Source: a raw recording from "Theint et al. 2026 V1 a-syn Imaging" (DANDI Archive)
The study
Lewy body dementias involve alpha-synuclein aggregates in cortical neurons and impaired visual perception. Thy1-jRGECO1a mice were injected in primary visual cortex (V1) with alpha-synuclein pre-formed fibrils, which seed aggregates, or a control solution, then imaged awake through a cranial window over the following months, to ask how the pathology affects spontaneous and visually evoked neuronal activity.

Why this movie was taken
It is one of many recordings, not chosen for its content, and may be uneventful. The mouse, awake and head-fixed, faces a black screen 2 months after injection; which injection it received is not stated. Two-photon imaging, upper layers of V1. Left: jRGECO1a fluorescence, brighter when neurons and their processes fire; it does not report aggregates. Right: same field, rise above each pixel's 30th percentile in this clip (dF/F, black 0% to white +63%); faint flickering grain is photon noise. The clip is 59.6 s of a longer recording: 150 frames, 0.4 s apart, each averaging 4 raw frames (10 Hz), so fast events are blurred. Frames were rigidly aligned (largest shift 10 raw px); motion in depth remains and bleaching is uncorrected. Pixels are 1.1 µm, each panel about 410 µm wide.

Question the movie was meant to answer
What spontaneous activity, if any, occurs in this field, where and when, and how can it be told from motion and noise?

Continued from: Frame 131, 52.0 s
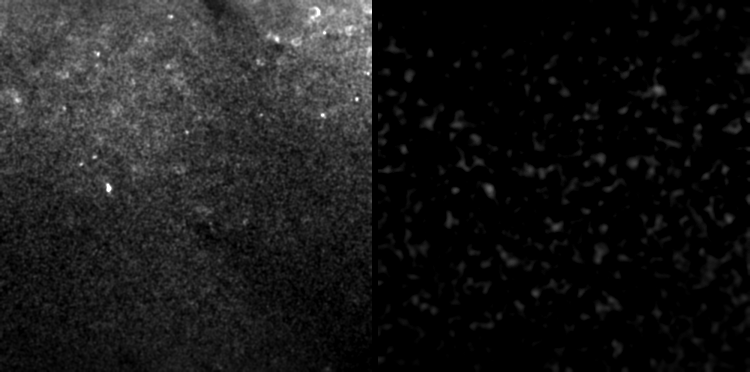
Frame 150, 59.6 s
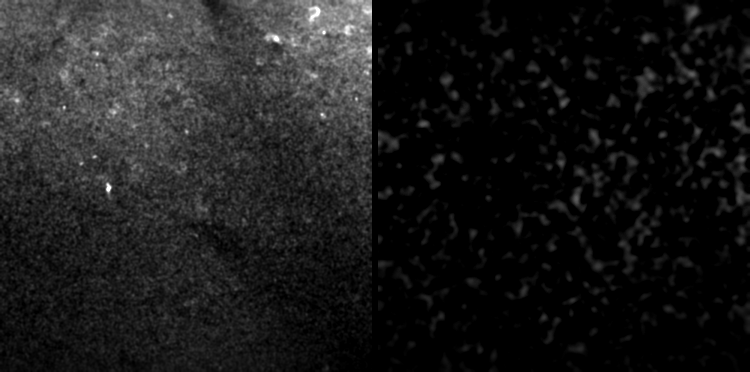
V1 ends the clip with another broad rise, a lull, a few separate bursts and a last brief rise. The neuropil signal is widespread at 53.2 s, shifts toward the better-labelled edge by 54.4 s and is mostly gone by 55.2 s; the pale cell beside the vessel shadow fires within it at 54.0 s. Puncta keep their contrast until 55.2 s and soften slightly at 55.6-56.0 s, so shared synaptic drive explains the rise and a small focal change may deepen the fall.

At 56.4 s a soma that also flashed at 9.6 s brightens and fades over two views. At 57.2 s almost no soma exceeds photon noise. At 58.4 s two somata about 260 µm apart brighten strongly while the neuropil stays low and the puncta hold, as expected from spike bursts in individual cells. One stays at its peak at 58.8 s as the neuropil lifts by about 9%, the other is fading, and both are near background by 59.2 s. Diffuse fluorescence is about 5% lower in these last 12 s, so weak events are easier to miss.

Overall, the clip supports sparse, mostly staggered firing of single neurons within repeated broad neuropil rises that are probably shared activity. Nothing here reveals the treatment.

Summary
Excitatory V1 neurons carry jRGECO1a. Spikes open calcium channels, calcium binds the sensor, and fluorescence falls quickly as calcium is cleared, halving in 110-180 ms in these mice (PMC6181368). A signal lost within 0.4 s is therefore expected after a short burst, and one lasting several views means continued spiking. Here, individual somata brightened at scattered sites, usually for one or two views, and many of them more than once. One ring-shaped cell fired at 4.8-5.6, 10.8-11.2, 13.2 and 35.2-35.6 s. Another, with a dendrite visible at 6.8 s, fired again at 18.8 s and for about five seconds from 26.0 to 30.8 s. Others were active at 32.0-32.4, 41.6-42.4, 46.4-47.6 and 58.4-58.8 s. Several somata rose together at 4.8, 18.0 and 41.6 s.

Between these events the cells in focus were often quiet, as at 33.2-34.8 s and 57.2 s. Neuropil signal rose by about 6-14% again and again (for example 4.8, 18.4, 21.6, 22.8, 26.4, 38.8 and 50.0 s) and usually fell within about a second. Resting puncta mostly kept their contrast through these rises, so shared activity explains them better than tissue displacement. The last ten seconds held the fewest somatic events, but diffuse fluorescence had also sunk by about 5%, which hides weak ones.

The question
Mostly yes. The movie supports sparse, mostly staggered firing in single neurons, and makes shared activity probable without proving it. The strongest evidence for firing is a soma that brightens repeatedly at the same place while nearby puncta hold (the ring cell), shows its dendrite (6.8 s), or stays bright over many views (26.0-30.8 s). Motion is told apart by what it does to inactive structures: puncta lost about 30% of their contrast in the opening second and about half at 30.0 s, when dF/F split into bright and dark crescents, and slightly less at 6.4, 50.0 and 55.6 s. They did not change with the broad signal in general, and soma-sized events were about twice as frequent during broad rises. A steadier recording from the same mouse two months later shows broad fluctuations at least as large, and neuropil in mouse V1 is known to vary coherently over at least 200 µm (PMC5519560). Photon noise is fine grain without soma shape or persistence. Small local focal changes remain possible, so rates are approximate, and treatment cannot be inferred.

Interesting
1. Some puncta stay bright throughout, especially the largest. They could be jRGECO1a accumulated in lysosomes, known in these mice (PMC6181368), or lipofuscin. I am confident they are mostly not firing, but unsure of their identity. Emission spectra, lysosomal staining and sensor-negative littermates would separate these.

2. Broad neuropil rises recur, often seconds apart, and at 18.0 s several somata flare one view before the neuropil peaks. Changes in arousal or small movements could raise synaptic drive across V1. That the signal is neuropil calcium is likely; the behavioural cause is a guess. Recording running, pupil and face, with a calcium-insensitive second fluorophore and fast volumetric imaging, would test it.

3. Resting fluorescence and visible somata are concentrated toward one side. This could reflect a tilted imaging plane, uneven transgene expression, poor optical access, or loss of cells or neuropil. Tilt or optics seem likeliest to me, with low confidence; loss is speculative. A z-stack, vessel angiogram and registered post-mortem staining for neurons, sensor and phosphorylated alpha-synuclein would distinguish them.

